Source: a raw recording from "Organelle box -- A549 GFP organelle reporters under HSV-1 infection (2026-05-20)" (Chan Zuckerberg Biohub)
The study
Live A549 human lung adenocarcinoma cells, each well carrying one GFP-tagged organelle marker, are filmed uninfected or with mCherry-tagged herpes simplex virus 1 (HSV-1) at MOI 3. The collection covers eight markers; this one is RAB11A.

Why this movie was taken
It is one of 16 fields of infected well C5; an uninfected well, D5 (9 fields), has the same marker. Nobody chose it for what it shows. Four panels of one field: top left, GFP-RAB11A (recycling endosomes), maximum projection that may not span the whole cell depth; top right, label-free phase, one plane; bottom left, the virus's mCherry, which fills infected cells, one plane; bottom right, Hoechst (DNA), one plane. Spinning-disk confocal, 8 frames at 0, 3, 6, 9, 12, 15, 18 and 21 h after virus was added; 0.349 µm per pixel. Cells can move, divide or detach unseen between frames. Contrast is fixed, with gamma 0.7; the brightest parts can saturate. Bleaching, drift and focus are uncorrected. Fields of one well may overlap and are not independent replicates.

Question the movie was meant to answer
Over 21 h after virus is added, do the RAB11A signal, cell shape, viral mCherry and nuclear DNA stain change, and if so when and in which cells?

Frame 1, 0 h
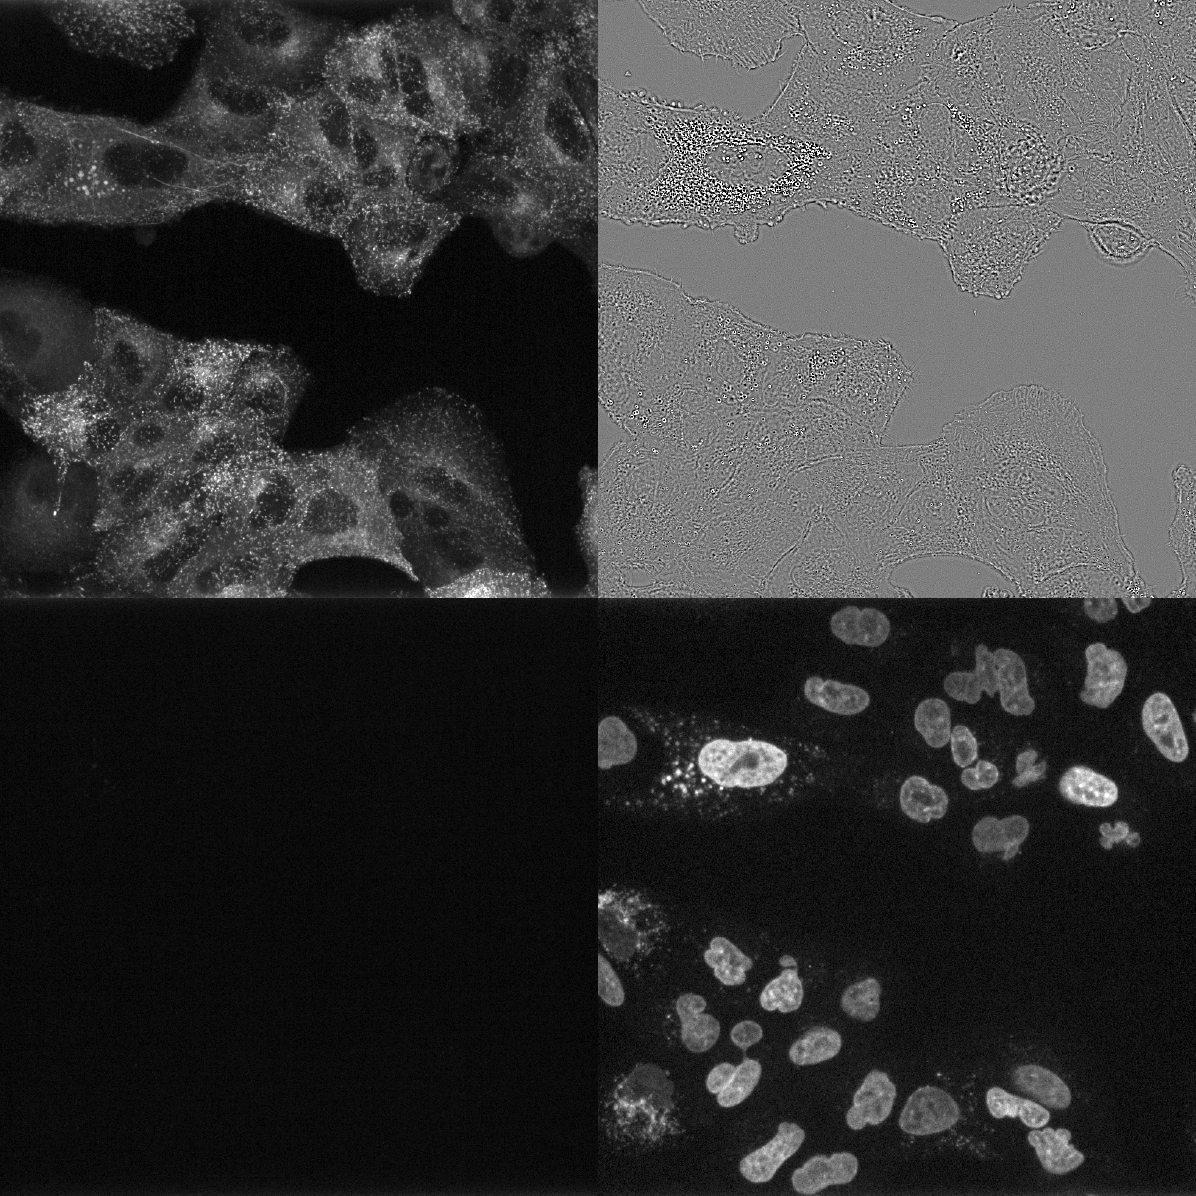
These A549 cells spread as flat epithelial islands with cell-free gaps between them, and they are not yet visibly infected. RAB11A is a small GTPase on recycling endosomes that, with its effectors and motors, returns internalised receptors and membrane to the cell surface. Here GFP-RAB11A marks fine puncta throughout the cytoplasm, denser beside the nucleus in several cells, as expected for a pericentrosomal recycling compartment, over a diffuse pool that is probably cytosolic. Expression or membrane loading varies: two broad, well-spread cells at the lower island's left edge have mostly diffuse signal.

HSV-1 must enter, deliver its genome to the nucleus and express genes before mCherry can fill a cell, so the absent mCherry fits time zero but cannot show which cells have taken up virus. The experiment asks whether replication, and the envelopment and export of virions that use host membranes, then disturbs this compartment.

Many nuclei are already lobed or fragmented, and one pair seems joined by a thin bridge. Uninfected cells have such nuclei too, so odd nuclear shape alone will not signify infection. One granular cell in the upper island has a bright nucleus and Hoechst-positive cytoplasmic spots, probably dye trapped in lysosomes; it may be stressed independently of the virus. Similar spots surround the nuclei of the two diffuse-RAB11A cells.

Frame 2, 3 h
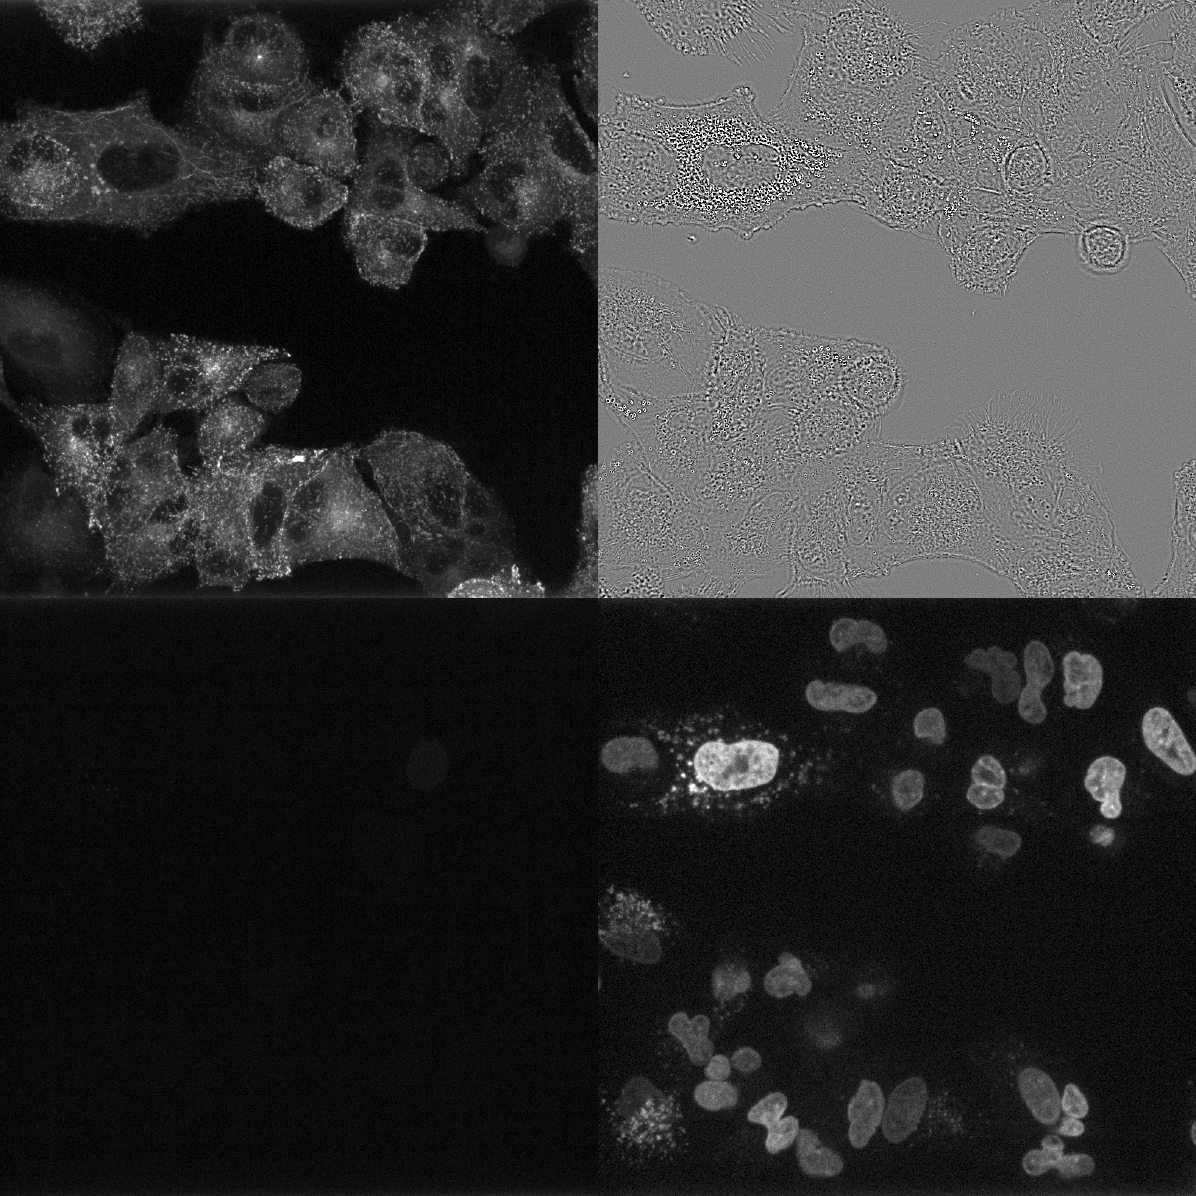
The cells are pulling in their margins and becoming more compact, while viral expression is only just detectable. The large cell at the lower island's right has drawn back its edge, leaving fine retraction fibres, and several neighbours now have rounder, more distinct outlines. Some nuclei in the lower island blur, probably because contracting cells lift them out of the single plane. Uninfected cells imaged at the same intervals spread further over these three hours, so handling or light alone does not explain the retraction. HSV-1 can disrupt cytoskeleton and adhesion early, but with one well of each kind, exposure to the inoculum cannot be separated from viral gene expression.

RAB11A keeps its scattered puncta and juxtanuclear foci. One upper-island cell now has a tight bright focus, but the polygonal cell at that island's lower edge had a stronger one at 0 h, and uninfected cells carry similar foci. This is probably the ordinary pericentrosomal recycling compartment, with little sign yet of infection-driven clustering.

Faint mCherry fills one small, rounded cell, where a granular cell with a fragmented nucleus lay at 0 h, and is just above background in a cell at the field's upper edge. This is probably the first viral expression, though autofluorescence of a dying cell is possible for the rounded one. The dye-spotted cell remains spread and mCherry-negative.

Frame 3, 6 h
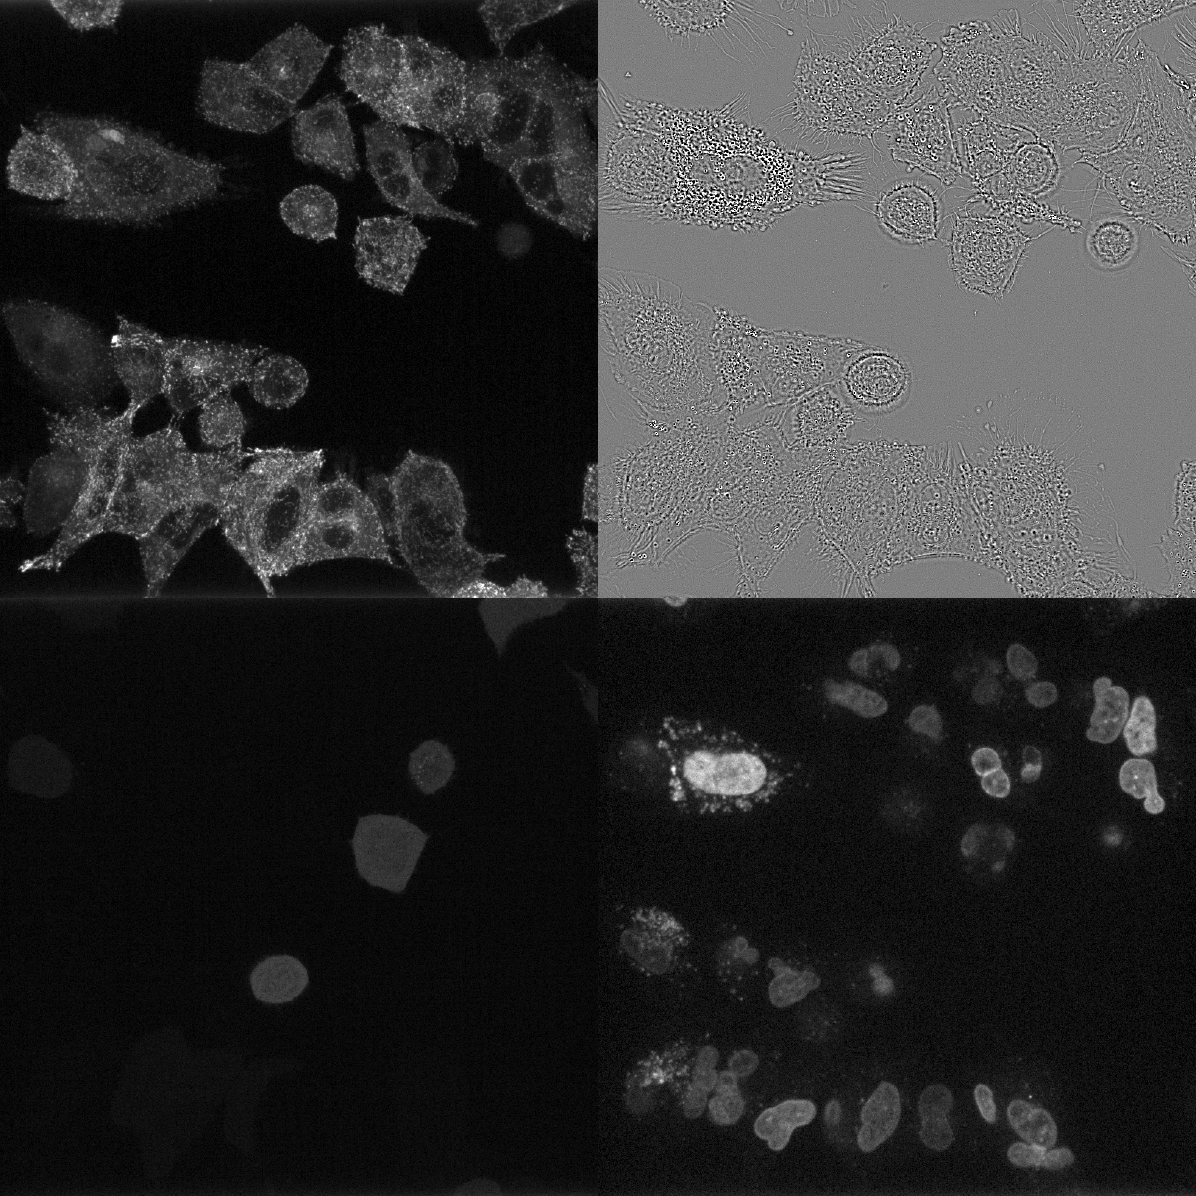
Viral gene expression is now established in a minority of cells, and the islands are coming apart. mCherry fills about five cells clearly and a few lower-island cells faintly. The first positive cell persists with about four times its earlier signal, making dying-cell autofluorescence less likely.

In two positive cells, the polygonal one below the upper island and that first one, Hoechst has moved into patches or a cap at the nuclear edge, leaving a dim interior. HSV-1 replication compartments push host chromatin to the nuclear edge (PMC5378911), so this is probably productive infection, though focus and early apoptosis could contribute.

Contraction is wider than mCherry: many negative cells, including the dye-spotted one, trail retraction fibres, and one negative cell has rounded up. The islands have lost about a fifth of the area they covered at 0 h, whereas uninfected islands have expanded by about a tenth or less. An occasional uninfected cell also retracts, but there is no general withdrawal, so the negative cells here may be infected without detectable expression yet, or responding to the inoculum or to neighbours.

RAB11A's juxtanuclear foci persist in one upper-island cell and one lower-island cell, while the positive polygonal cell has lost its focus and has puncta throughout. Early viral expression is therefore not accompanied by consistent centrosomal clustering.

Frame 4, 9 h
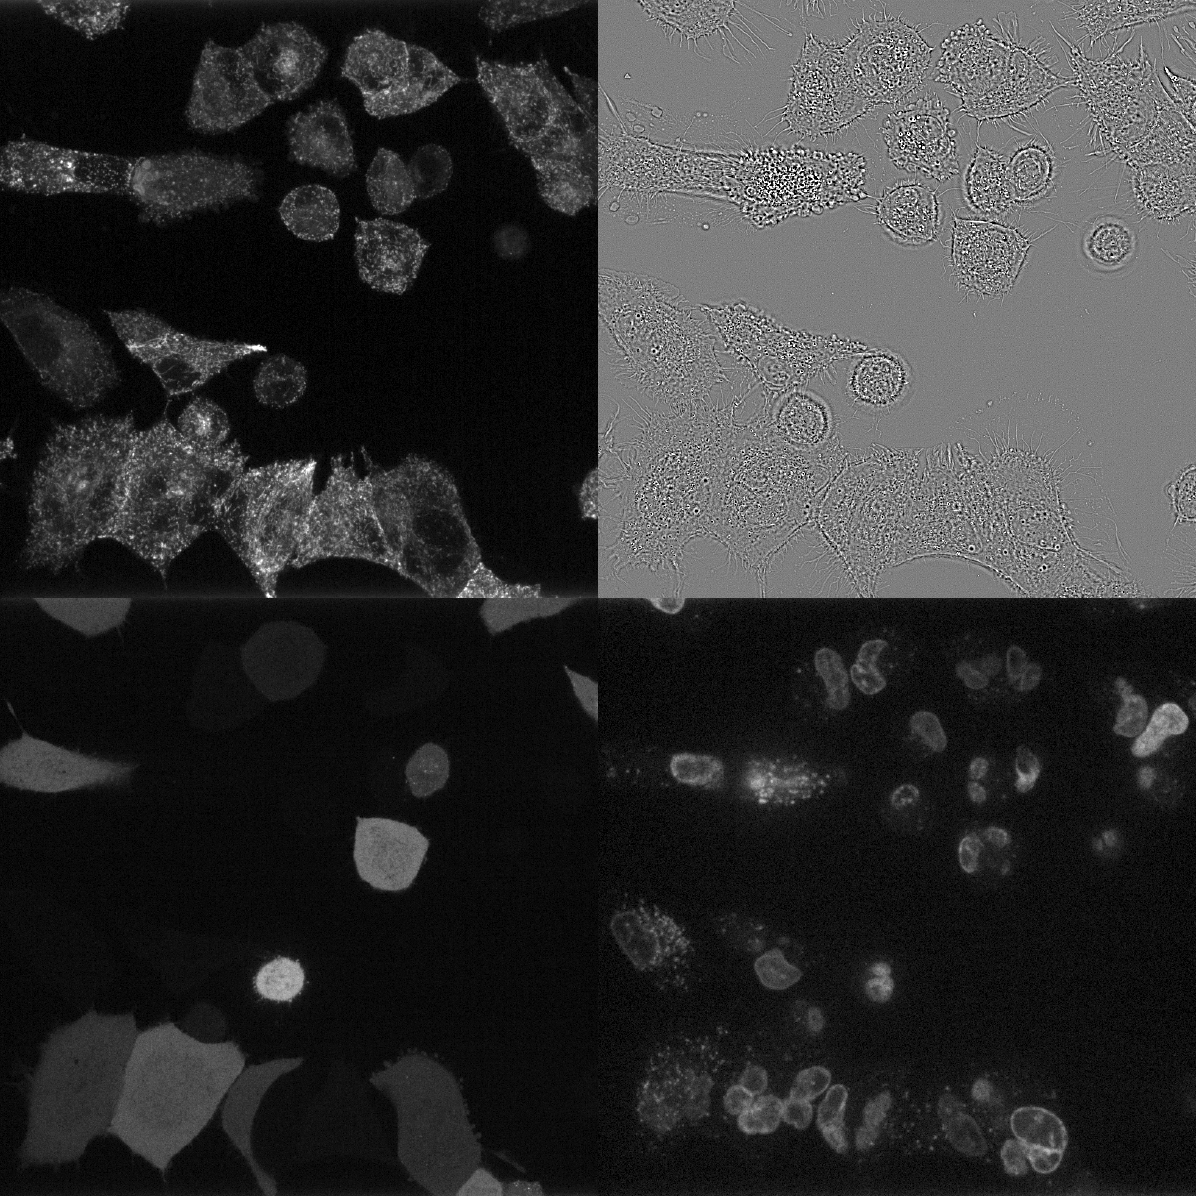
Viral gene expression is spreading to more cells and rising in those already positive, so infection is advancing asynchronously. mCherry now clearly fills several lower-island cells and appears faintly in the upper island. The small rounded cell beside the lower island is brightest, though shrinkage may also concentrate its signal. It and the polygonal cell have risen three- to fourfold since 6 h, whereas the first positive cell has not quite doubled: an early start has not made it the strongest producer.

More nuclei, including those of the polygonal cell and the rightmost lower-island cell, show Hoechst-rich rims around dim interiors. This strengthens the case for replication compartments displacing chromatin, although changes in focus contribute.

Shape still does not track mCherry: two strongly positive lower-island cells are broadly spread, while the rounded cell beside the polygonal one and the contracted dye-spotted cell remain essentially negative. The positive cell beside the dye-spotted one, rounded at 6 h, has stretched out along it, so rounding can reverse.

RAB11A remains punctate in positive cells. The juxtanuclear focus seen at 3 and 6 h persists and broadens in a faintly positive upper-island cell, and a weak one returns in the polygonal cell, so clustering is stable in some cells and fluctuates in others rather than following infection stage alone.

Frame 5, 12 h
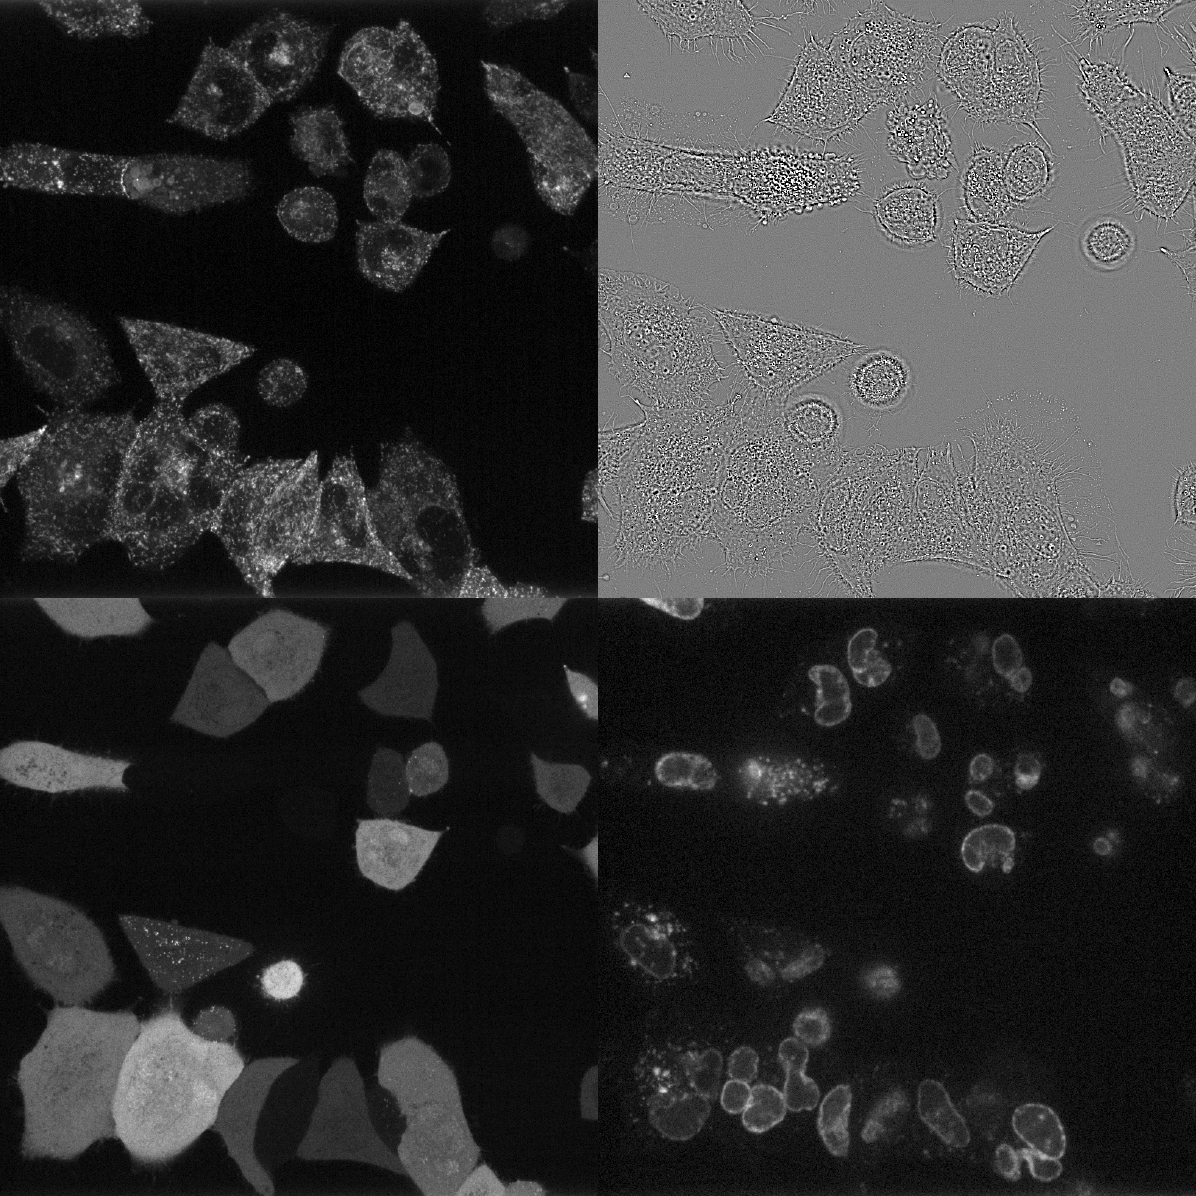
Viral gene expression now reaches most cells, still at different rates. mCherry has risen sharply in the upper-island pair and in the broad diffuse-RAB11A cell, which was barely above background at 9 h, while one spread lower-island cell now rivals the small rounded one. The dye-spotted cell and the granular cell above the rounded one remain essentially negative, so stress-like shape still does not predict expression.

The triangular cell holds many mCherry puncta over a faint fill; these may be viral assemblies or protein in endosomes or lysosomes, and these frames cannot distinguish them. They hardly coincide with its scattered RAB11A puncta.

Hoechst rims are sharper in the upper pair, and the polygonal cell's DNA forms a horseshoe, supporting chromatin displacement by replication compartments.

RAB11A gathers beside the nuclei of the upper pair, the polygonal cell and two strongly positive lower-island cells. Several are broadly spread, so crowding by shrinkage does not explain it. In other work, HSV-1 takes its envelope from recycling endocytic membranes and needs Rab11 to do so (PMC8262985); recruitment here is a guess, since other positive cells keep scattered puncta.

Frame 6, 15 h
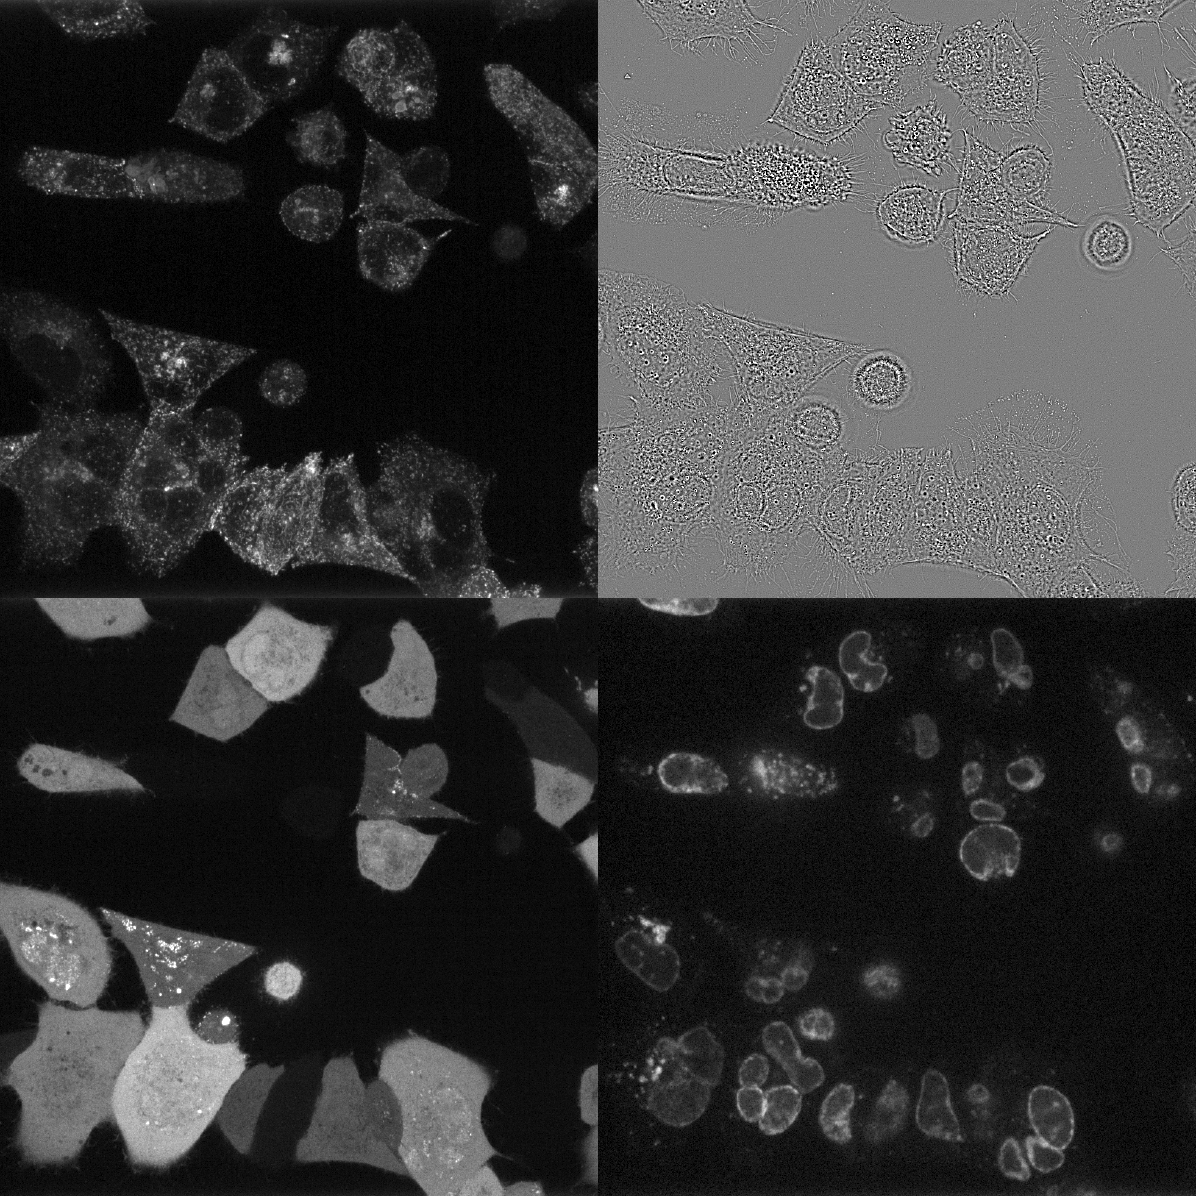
Viral expression is still climbing in late starters but levelling off in early ones: mCherry rises strongly in the upper-island pair, the crescent-shaped cell and the broad diffuse-RAB11A cell, while the polygonal and small rounded cells do not rise and the brightest spread cell gains about a quarter. The dye-spotted and granular cells remain essentially negative.

The triangular cell's mCherry puncta have grown into coarse cytoplasmic clusters, with others in the cell above the polygonal one. In the broad cell, by contrast, the new bodies lie almost entirely inside the Hoechst-defined nuclear rim and avoid its dye-filled perinuclear granules. They are therefore probably viral protein in the nucleus rather than lysosomal, though one plane cannot exclude bodies pressed against it; the triangular cell's clusters could still be either. The cell above the polygonal one has respread into points, so contraction is reversible.

RAB11A condenses beside the nuclei of the triangular cell and one upper-pair cell, but dims and partly disperses in the two strongly positive lower-island cells. Weakly positive neighbours stay bright and uninfected fields hold their signal, so bleaching alone cannot explain this. Viral shutoff of host synthesis (PMC7925104) could prevent replacement of the reporter, which would be loss of protein rather than of endosomes.

The polygonal cell's chromatin horseshoe has become a larger, nearly closed rim, consistent with expanding replication compartments.

